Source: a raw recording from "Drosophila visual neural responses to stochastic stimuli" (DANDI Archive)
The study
The authors manipulate ion channel expression in single neuron types of the fruit fly motion-detection circuit and ask how the timing of excitatory and inhibitory inputs relates to the speed tuning of the direction-selective T4 and T5 cells. Tm3 and Mi1 excite T4; Mi4 and CT1 inhibit it.

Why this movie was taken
It is one of many recordings of input neurons made during visual stimulation, collected to compare response dynamics between control and manipulated flies. This living female is, going by its label (Tm3_GC6f_Mi1), a genetic control: Mi1 driver, no manipulation. Tm3 neurons in the optic lobe express GCaMP6f, which brightens as calcium rises. Two-photon imaging, 930 nm excitation; one grey fluorescence panel. The clip is 0 to 59.69 s, 195 frames about 0.31 s apart, each averaging 4 raw frames (725-1504 of 11577), so fast changes are blurred. Timing assumes 13 Hz; a series header says 3 Hz, taken to be an error. Frames appear already motion-corrected, so black margins and jumps may occur. Contrast is fixed; scale, orientation and the stimulus shown are not recorded. Horizontal stripes or uniform flicker are probably stray stimulus light. No structures are labelled.

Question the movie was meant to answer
How does Tm3 calcium fluorescence vary over time and across the field during a visual-stimulus session in a control fly?

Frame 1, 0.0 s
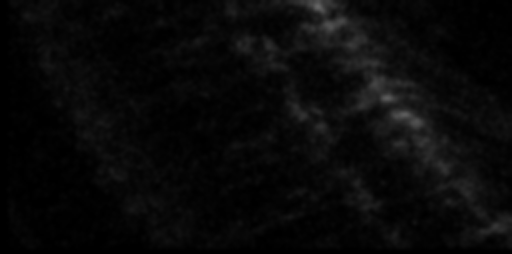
Tm3 neurons are columnar cells of the fly's optic lobe, repeated across the medulla so that neighbouring cells sample neighbouring points in visual space. From other work, lamina neurons, chiefly L1, drive them at brightening (ON) edges. Their neurites cross the medulla, branch at several depths and continue to the lobula; in the proximal medulla, their cholinergic terminals excite T4 dendrites. T4 combines this fast excitation with Mi1 input and with inhibition from Mi4 and CT1, so the timing of Tm3 activity helps set its speed tuning. This recording asks how Tm3 calcium, reported by GCaMP6f, follows visual stimulation when no channel has been manipulated.

The Tm3 arbors form a patchy bright band, a weaker parallel band beside it and a much fainter, broader one farther away, with thin strands in the gaps that are probably neurites running between layers. This fits stacked medulla arbor layers, though which band is which cannot be settled here. A few bouton-sized patches in the strongest band stand out from a modest overall signal. One frame sets no baseline, so it cannot tell whether those patches are active or simply hold more indicator or membrane in focus, nor whether a stimulus is on.

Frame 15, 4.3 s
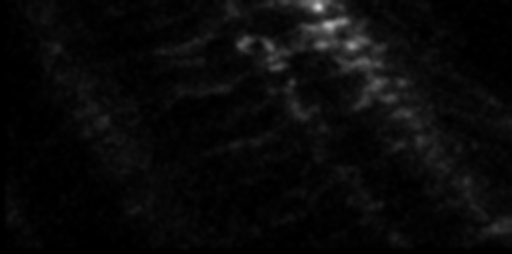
A group of Tm3 neurons in neighbouring columns has just become active, after about three seconds of low calcium. GCaMP6f signal drops across the bands by 0.6 s and stays low through 2.8 s. It edges up at one end of the strongest band by 3.7 s, then jumps within about 0.6 s. Boutons there brighten together with the adjacent stretch of the weaker parallel band and thin neurites reaching toward the faint far band, while the opposite end barely changes. Shared brightening across layers suggests that calcium rises throughout the same columnar cells, probably as local ON input depolarises them and opens voltage-gated calcium channels. The regional restriction fits retinotopy, with only part of visual space stimulated, but the stimulus is unknown, and a slight focus shift could also sharpen the neurites.

The low stretch now gives a baseline. The first frame stood about twofold above it in this end and in the middle columns alike, so an earlier response was probably still decaying there when the clip began.

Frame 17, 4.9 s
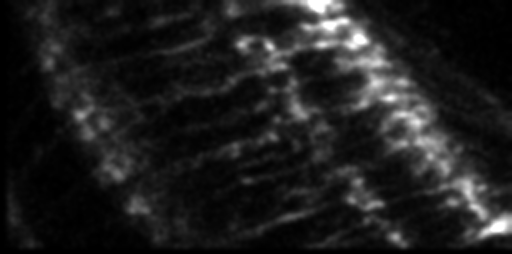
Tm3 activity is spreading from column to column: within about 0.6 s, calcium rises from the end of the array that responded first to the opposite end. By 4.6 s the GCaMP6f rise has reached the middle columns and the far end is beginning to brighten. By 4.9 s the leading boutons have nearly levelled off or reached the display limit, while later columns are still climbing. The weaker parallel band, the faint far band and the neurites between them brighten too, strengthening the case that the same columnar cells span all three layers.

This order fits an ON edge sweeping across the retinotopic map, each Tm3 depolarising when its lamina input is driven, rather than excitation passing between Tm3 cells. A broader stimulus with different response delays would look similar. The regional restriction I described at 4.3 s was therefore only the leading part of a wider response, and a focus shift alone explains this sequence poorly.

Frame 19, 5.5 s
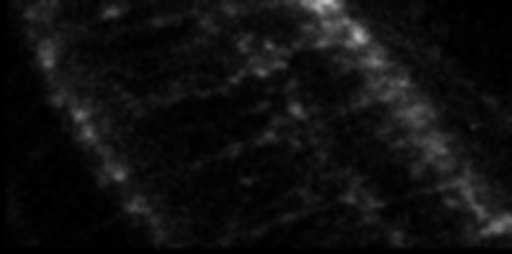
Tm3 neurons are ending their response: calcium begins to fall in every column by 5.2 s and has dropped steeply by 5.5 s, when many neurites are barely visible. The middle columns lose about half of their GCaMP6f rise in the first 0.3 s. The leading end, first to switch on, gives up little until the second step, although its brightest boutons are at the display limit. Depolarising input has probably ended or reversed, closing voltage-gated channels while pumps and buffers clear calcium. The decay is about as fast as GCaMP6f usually allows, so calcium itself may have fallen sooner. From other work, Tm3 is band-pass, its response to a step decaying back to baseline (PMC7069908), suiting it to give T4 brief, fast excitation.

The fall therefore does not repeat the column-to-column order of the rise, which weakens the sweeping-edge reading at 4.9 s; a broad stimulus change could have ended the response everywhere, with more strongly driven columns lasting longer. The far band peaks about one frame later in part of its length, keeps more of its signal and looks narrower. Its terminals may clear calcium more slowly, or receive separate input, but a small focus shift could contribute.

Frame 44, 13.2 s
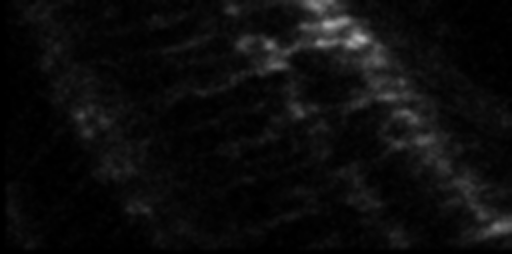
Tm3 neurons give a second, smaller response before they rest, and then respond again after about three seconds, which fits separate stimulus presentations with a pause between them. Calcium falls to 6.2 s, but by 6.5 s GCaMP6f rises again in the leading and middle columns of both nearer bands, to less than half of the 4.9 s peak, and fades after 6.8 s. ON drive has probably returned briefly to that part of the retinotopic map. By 8.0 s calcium is low, and it stays near rest in all three layers through 10.8 s.

By 12.0 s boutons and neurites light up strongly at the end that led the first response and in the middle columns, while the opposite end changes little. Probably only part of the map received effective ON drive. The same bouton pattern at 6.8 and 12.0 s points to the same cells being re-engaged.

By 13.2 s the nearer bands have dimmed but remain above rest. The far band holds its level meanwhile, again suggesting slower calcium decay there, though small focus shifts remain possible.

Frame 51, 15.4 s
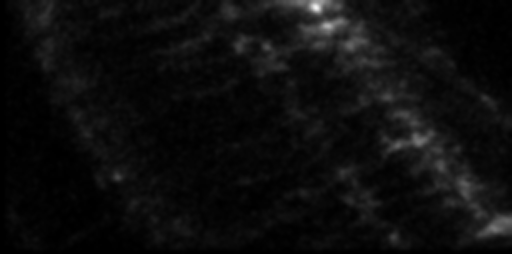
Tm3 neurons at the two ends of the array now respond at different times, so the drive is local in visual space. While columns at the end that was active at 12.0 s keep decaying, the opposite end flares at 14.2 s: its boutons, the adjacent stretch of the weaker band and a connecting neurite brighten together, then fall back by 14.8 s. This shows that those columns are responsive, and that their silence at 12.0 s probably reflected missing ON drive.

Calcium rises again there at 15.1 s, more weakly and reaching into the middle columns. By 15.4 s middle boutons are still brightening and the first end has lit up, while the opposite end dims. That order reverses the one at 4.6–4.9 s, fitting an edge moving the other way or independently flickering regions. It argues against a fixed delay between columns.

The far band's patches have mostly faded by 14.8 s, consistent with slow decay. A faint strand outside the strongest band, already visible at 4.9 s, brightens again with the leading end at 15.4 s, so it is probably a labelled neurite or bundle that shares this activity.

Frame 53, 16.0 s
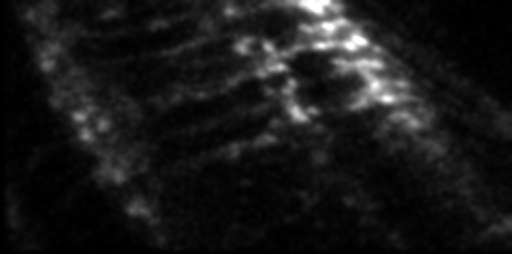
Tm3 neurons at the end that led the first response are strongly active again, and calcium is rising progressively toward the middle columns while the opposite end dims. Boutons at the leading end flare by 15.7 s. By 16.0 s the brightest leading patch has stopped growing, yet boutons farther along the strongest band and the adjacent weaker band are still climbing, and another neurite lights up beyond those active earlier. This staggered rise repeats the direction seen at 4.6–4.9 s and fits ON drive moving across the retinotopic map, though local flicker could also produce it.

The first end lighting up at 15.4 s was therefore probably the start of a new response, not the end of a reversed sweep as I suggested.

The far band brightens in the same order, with patches farther along it strengthening at 16.0 s. That favours shared columnar activity over separate input there, without excluding a small focus contribution.

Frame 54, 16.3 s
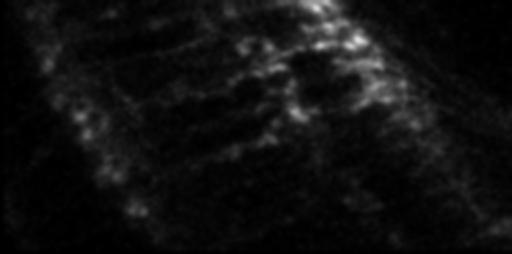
Tm3 neurons at the leading end and in the middle columns are now shutting off together: calcium falls across both nearer bands within a single 0.3 s step. GCaMP6f in the strongest band, including the middle boutons that were still climbing at 16.0 s, and in the weaker band each loses close to half of its rise above rest. The common fall suggests that the drive ended or reversed over a wide region, letting voltage-gated channels close and calcium clear along the whole length of these cells.

The opposite end shows no rise beyond frame-to-frame flicker. The progression I described at 16.0 s therefore stopped in the middle columns, which fits local flicker or an interrupted stimulus better than an edge crossing the whole array.

The far band fades almost as fast, including its farthest bright patch, and keeps only slightly more of its rise. Any slower clearance in those terminals is therefore small in this response.

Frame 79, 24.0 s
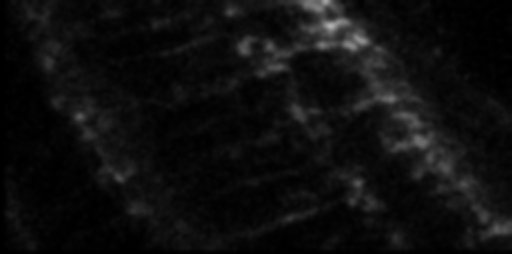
Tm3 neurons return to rest for at least four seconds and then respond again, with activity shifting from one set of columns to another. GCaMP6f signal is low in all three layers from 17.5 to 21.5 s, the third such lull, which fits separate stimulus presentations. By 22.8 s boutons and neurites at the leading end are intensely active while the opposite end is only slightly above rest. The middle columns flare briefly at 23.1 s. By 24.0 s the leading end has dimmed, and calcium has risen toward the opposite end in the strongest band, in boutons of the weaker band and in a neurite there.

This order, from leading end through middle to opposite end, takes more than a second, slower than at 4.3–4.9 s. A slow ON edge crossing the retinotopic map would produce it, but local flicker could too, since the middle columns reach a lower peak than at 16.0 s while the leading end stays active beside them.

The far band is near rest by 17.5 s, so any slower clearance I proposed there lasts little more than a second. Its stronger signal at 24.0 s, after the leading end's peak, could be a lagged response or reflect the newly active columns.

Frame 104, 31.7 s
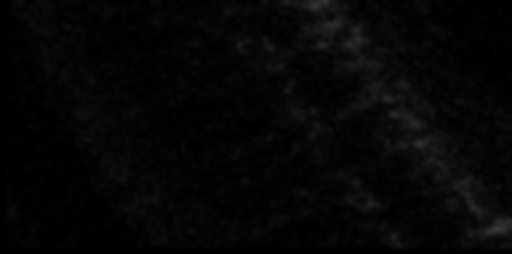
Tm3 neurons at the two ends of the array fire in turn and then together before the array shuts down, leaving it near rest for about four seconds. The opposite end peaks at 24.6 s while the leading end falls toward rest by 24.9 s. By 25.5 s calcium jumps at the leading end about threefold within 0.3 s, with the opposite end still strongly active and some middle columns quiet between them. Activity then spreads into the middle by 26.2 s as both ends fade. One ON edge could not easily drive both ends at once, so this fits local flicker or more than one edge.

The far band near the leading end climbs from 24.3 s, before the nearer boutons there jump. Its terminals therefore do not always lag; the neurites run obliquely between layers, so some of those terminals probably belong to columns whose nearer arbors lie outside the field.

By 26.5 s all layers are decaying, with a changed bouton pattern that suggests a small focus shift. By 27.7 s all are dim. This fourth lull, about ten seconds after the third began, fits repeated trials of roughly five seconds of stimulation and a pause. The residual glow is probably resting GCaMP6f.

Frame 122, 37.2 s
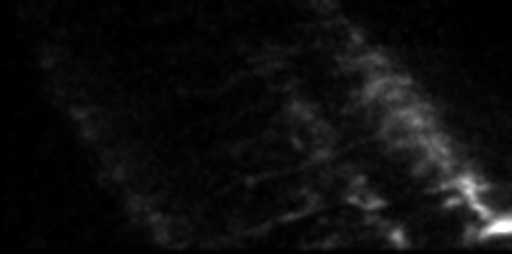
Tm3 neurons leave the longest rest so far and respond in two stages, at the leading end and then at the opposite end. GCaMP6f stays near baseline in all layers through 34.5 s, apart from weak, brief rises at the leading end near 32.3 and 32.9 s. From 35.1 s calcium climbs at the leading end, where boutons in both nearer bands and a row of neurites light up together. The middle columns and, more weakly, the opposite end follow by 36.0 s, and most of the array has eased by 36.3 s. The opposite end then climbs alone from 36.6 s. By 37.2 s it is intensely active, with its weaker-band boutons, a connecting neurite and nearby far-band patches, and the middle columns have begun to rise beside it.

Because the first wave fades before the second starts, ON drive probably reached these ends separately, rather than as one edge crossing the map. At 37.2 s the leading end drops slightly below its resting signal and the middle arbors look diffuse, so the tissue has probably shifted in focus; that hardly explains so strong a multilayer rise.

This lull lasted about seven seconds, so the regular trial timing I proposed at 31.7 s looks doubtful.

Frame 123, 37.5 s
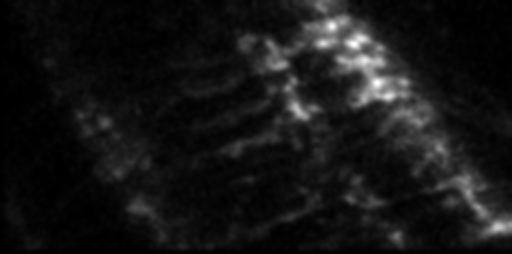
Tm3 activity is moving from the opposite end toward the leading end. Within one 0.3 s step, GCaMP6f brightens strongly in the middle columns and in the leading-end boutons next to them, in the adjacent weaker-band boutons and in several neurites running toward the far band, while the most active boutons at the opposite end dim. The outermost leading boutons rise less so far. Calcium is therefore rising in one set of columns while falling in another, as voltage-gated channels probably open and close with local ON input.

The peak sat at the opposite end at 36.9–37.2 s and has now reached the middle, the reverse of the order at 4.3–4.9 s. An ON edge crossing the retinotopic map in the other direction fits, though stochastic local flicker could also do this.

Resting outlines that were blurred at 37.2 s are crisp again, so refocusing probably exaggerates the leading end's jump. The gain remains large against 36.9 s, when those outlines were clearer. Far-band patches brighten farther from the leading end first, in the same order as the nearer bands.

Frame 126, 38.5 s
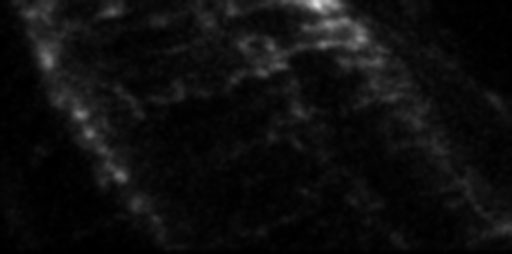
Tm3 neurons hand their activity outward, toward the far edge of the leading end, and then shut down. By 37.8 s, boutons at that edge and the neurites beside them reach their strongest GCaMP6f signal, while boutons nearer the middle, bright at 37.5 s, are already dimming and the opposite end keeps fading. All nearer-band columns then fall together through 38.5 s, leaving only the outermost boutons clearly active. Local ON drive has probably ended, letting calcium channels close and calcium clear.

This completes a sweep from the opposite end to the leading end in about 0.9 s, visible in all three layers. Opposite orders at 4.3–4.9 and 36.9–37.8 s mean that no fixed delay between columns sets the sequence, so motion of ON edges in two directions is a good explanation, with local flicker still possible.

The far band continues to brighten until 38.2 s, especially near the leading end, and fades less by 38.5 s. Its narrower, beaded outline recalls 5.5 s, so lagging or slowly clearing terminals are plausible, although some refocusing may contribute. The faint strand outside the strongest band brightens with the leading end again.

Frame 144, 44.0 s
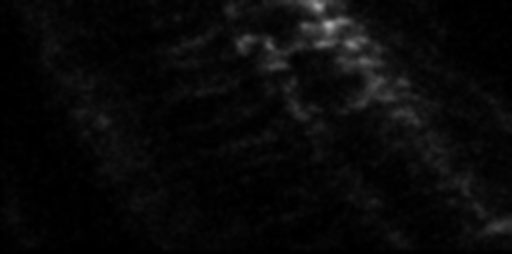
Tm3 neurons in the middle columns fire once more before the array goes quiet, so the shutdown I described at 38.5 s was only a brief pause there. By 39.4 s GCaMP6f is intense in middle boutons of the strongest band, with neighbouring weaker-band boutons and several neurites also lit, while the leading end has dimmed. ON drive has probably moved to these columns. By 40.3 s calcium has collapsed, and all layers stay near rest through 43.1 s.

By 44.0 s calcium is rising again, strongest at the leading end and grading off toward the middle. All five strong responses that followed a lull have involved the leading end early, which fits stimuli that repeatedly enter that part of visual space, although those columns could simply be more sensitive.

The far band is fading at 39.4 s despite strong middle-column activity, and rises only slightly at 44.0 s. Lagging terminals would explain this, but so would oblique neurites whose far terminals lie out of focus.

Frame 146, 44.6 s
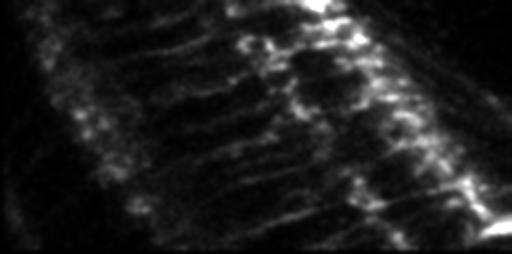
Tm3 neurons are now active along nearly the whole array, as calcium rises from the leading end to the opposite end within about 0.6 s. By 44.3 s GCaMP6f has jumped in leading-end and middle boutons of both nearer bands. By 44.6 s many leading boutons have levelled off or reached the display limit, while boutons at the opposite end climb most steeply, along with a neurite joining the two nearer bands there.

This closely repeats the order and pace seen at 4.3–4.9 s, and reverses the order of the sweep at 36.9–37.8 s. A fast ON edge crossing the retinotopic map fits, as does a broad brightening with different response delays; voltage-gated calcium entry probably follows in each column.

Far-band patches stay modest at 44.3 s and strengthen at 44.6 s. Those terminals are therefore not simply out of focus, as I suggested at 44.0 s, and a short lag now looks likelier.

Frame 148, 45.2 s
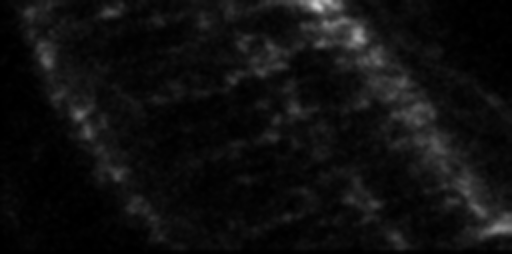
Tm3 neurons end this response across the whole array, but not in the order in which they switched on. By 44.9 s calcium is falling in every column, most steeply in the middle, and it falls further by 45.2 s. The leading end, first to rise, keeps most of its GCaMP6f signal for one more step, while the last columns to rise, at the opposite end, already lose about a quarter of theirs. Most connecting neurites nearly disappear by 45.2 s. Response duration therefore shortens from the leading end toward the opposite end, as after 4.9 s. A common loss or reversal of ON drive, followed by channel closure and calcium clearance, explains this better than an edge leaving each column in turn. That favours the broad brightening over the sweep I preferred at 44.6 s. Leading boutons may last longest because they were driven hardest, and their true peak is hidden by the display limit.

The far band again loses its diffuse signal while compact patches persist, and some near the leading end strengthen slightly. This recurs from 5.5 and 38.5 s, supporting lagging or slowly clearing terminals, though a small focus shift tied to the same moments remains possible.

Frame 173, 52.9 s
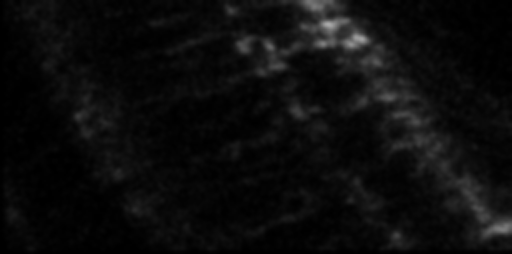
Tm3 neurons respond weakly once more, decay to rest and then respond again, repeating a pattern from the start of the recording. After falling to 45.8 s, GCaMP6f rises a second time at 46.2–46.5 s in the leading and middle columns and, less, at the opposite end, just as at 6.5 s. It reaches a faint resting level in all layers by 49.2 s and stays there at 50.5 s. By 51.7 s calcium is intense in boutons and neurites at the leading end and in the middle columns, with little change at the opposite end. By 52.9 s the active columns have dimmed but remain above rest.

The array-wide response, small rebound, lull and regional response closely match those from 4.3 to 13.2 s, about 40 s earlier. A repeating stimulus sequence would explain this, with the same columns driven each time. The regular timing I doubted at 37.2 s may therefore exist, but over this longer period.

Far-band patches had already faded by 46.5 s, so any slower clearance is brief. That band stays weak at 51.7 s and becomes only slightly patchier at 52.9 s, compatible with a lag.

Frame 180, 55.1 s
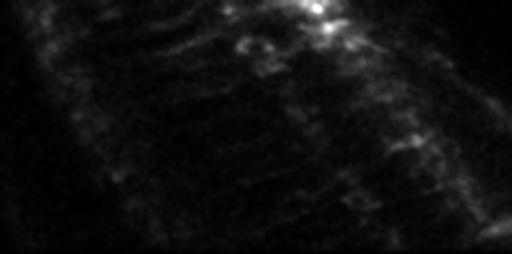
Tm3 neurons are replaying their earlier sequence: the opposite end responds, calcium falls, and activity returns to the leading end. GCaMP6f flares from 53.5 to 53.8 s in the opposite end's boutons in both nearer bands and in a neurite. It drops by 54.2 s, then rises more weakly and reaches the middle columns by 54.8 s. At 55.1 s leading-end boutons and neurites jump while the opposite end dims.

This matches 13.2–15.4 s step for step, about 39.7 s later, so a repeating stimulus is now much likelier than spontaneous activity or freshly random flicker. A replayed stochastic sequence would still fit, with local ON drive probably opening calcium channels in the same columns each time.

The faint strand outside the strongest band brightens with the leading end once more. It has done so in each strong leading-end response, including at 25.5 and 38.2 s, so it is probably an active neurite or bundle, and its return reflects the repeated drive. The far band brightens near the leading end within the same step, so any lag there is brief or inconsistent.

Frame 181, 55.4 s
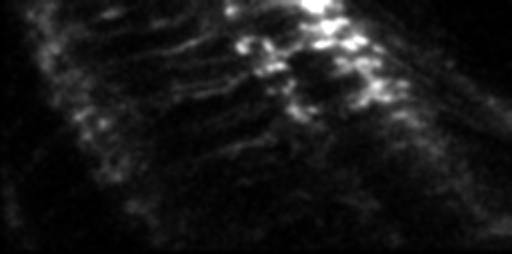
Tm3 neurons at the leading end and in the adjacent middle columns switch on strongly within this one 0.3 s step, while those at the opposite end fall toward rest. GCaMP6f jumps in boutons of both nearer bands, and several neurites running toward the far band light up, so calcium is rising along the length of these cells. The response ends rather abruptly among the middle columns, as expected if ON drive reaches only part of the retinotopic map and opens calcium channels there. The same flare came at 15.7 s, so the replay continues with a period near 39.7 s.

Far-band patches brighten in this same step, so any lag in their rise is shorter than the sampling here can resolve.

The strand outside the strongest band brightens further as the leading end does, which supports an active neurite or bundle. The bouton outlines also sharpen, so a small focus change may exaggerate the jump and the opposite end's loss.

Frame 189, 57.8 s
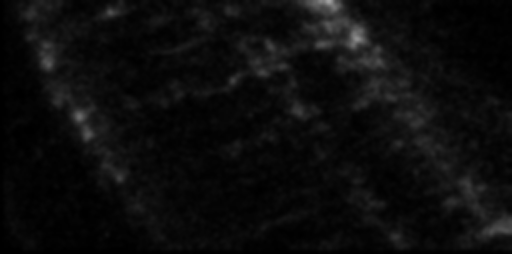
Tm3 neurons along the whole array are driven again in one step, and then settle to a raised level instead of returning to rest. At 55.7 s GCaMP6f is already easing in leading-end boutons, and by 56.0 s it has fallen to about half. At 56.3 s calcium rises at both ends together: the leading end recovers by about half again, the opposite end rises about threefold, and the weaker band, neurites and far band brighten with them. The rise then decays, quickly at the opposite end, but at 57.8 s the leading end still stands at over three times its resting signal.

No such flare followed 16.3 s, so the sequence departs here from the 39.7 s replay. The faint glow outside the tissue, probably stray stimulus light, steps up at the same moment and stays up. The display has therefore probably changed, and a simultaneous response fits a wide brightening better than an edge reaching the opposite end.

Far-band patches stay compact and bright through 57.8 s, at about four times rest. Continuing drive would explain this without slow clearance, although the band's narrowing leaves a focus shift possible.

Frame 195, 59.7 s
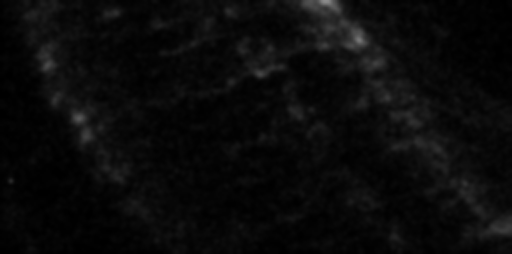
Tm3 neurons hold a raised calcium level to the end of the clip, sinking slowly, with no new burst. From 57.8 to 59.7 s GCaMP6f declines by roughly a fifth in the leading columns of both nearer bands and in the far band. The leading end still stands at nearly three times its resting signal, and the far band between about two and four times, while the opposite end is almost at rest. After 16.0 s the same boutons returned nearly to rest within about 1.5 s, so this plateau is too long for indicator unbinding and calcium clearance alone. Some drive probably continues in part of the retinotopic map.

The glow outside the tissue also stays up, which fits a lasting change in the display since 56.3 s. This stretch does not match the lull from 17.5 to 21.5 s, when all layers were at baseline, so the replay has ended or been replaced. From other work, Tm3 responses to a step decay back to baseline (PMC7069908); unresolved flicker or incomplete decay to a brighter scene could each sustain this level.

Far-band patches keep their places well above their level in earlier lulls, so resting indicator alone does not explain them, though a focus change may contribute.

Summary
Tm3 neurons turn ON signals from the lamina into brief excitation of T4. Here GCaMP6f shows calcium rising together in boutons of two medulla-like layers, the neurites joining them and often a fainter far layer, which fits activity throughout the same columnar cells. Local ON drive probably opens voltage-gated calcium channels; pumps and buffers then restore rest.

Responses alternated with lulls. Calcium rose along the array within about 0.6 s at 4.3–4.9 s, began falling by 5.2 s and rebounded weakly at 6.5 s. Regional responses followed at 12.0–16.3 and 22.8–26.2 s, including separate and, at 25.5 s, joint activation of the two ends. After a seven-second lull, the leading end responded (35.1–36.3 s), then activity swept from the opposite end back to the leading end (36.9–37.8 s) and the middle fired alone at 39.4 s. From 44.0 s the opening sequence recurred about 39.7 s later. At 56.3 s the whole array rose together, departing from that sequence, and calcium stayed above rest at the leading end through 59.7 s.

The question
Partly answered. Tm3 fluorescence varies in bursts, rising within one to a few frames, falling mostly within about a second or, in the longer responses, over two to three seconds, and separated by lulls of seconds. It also varies across columns: nearly the whole array responds at 4.9, 44.6 and 56.3 s, mainly the leading end and middle at 12.0 and 51.7 s, and the opposite end at 14.2, 24.6, 37.2 and 53.8 s. Activity crosses the array in both directions. The matching order at 4.3–16.0 and 44.0–55.7 s makes a repeating stimulus likely. Without the stimulus record, moving edges cannot be separated from flicker. Averaging blurs true kinetics, focus shifts affect some changes, the brightest boutons reach the display limit, and one control fly gives no comparison with manipulated flies.

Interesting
1. The leading end is first on and last off in the array-wide responses (4.3–5.5, 44.0–45.2 s), so response duration shortens along the array. A broad stimulus with graded strength, column-specific delays, or shared inhibition could explain this. Confidence in the pattern is moderate, in the cause low. Full-field flashes with faster imaging, with and without GABA receptor block, would test it.

2. The far band narrows to compact patches that outlast nearer-layer signals after strong responses (5.5, 38.5, 45.2 s), yet near the leading end it rose before the nearer boutons at 24.3–25.2 s. Terminals may clear calcium differently, belong to columns outside the field, or shift in focus. Confidence in a calcium difference is low. Volumetric imaging with a calcium-insensitive red marker would separate these.

3. Calcium settles at nearly three times rest at the leading end after 56.3 s, when glow outside the tissue also steps up and the 39.7 s replay breaks. A brighter or different stimulus is likely, with moderate confidence; why a transient cell stays active is unknown. The stimulus log and steps to several steady light levels would test it.

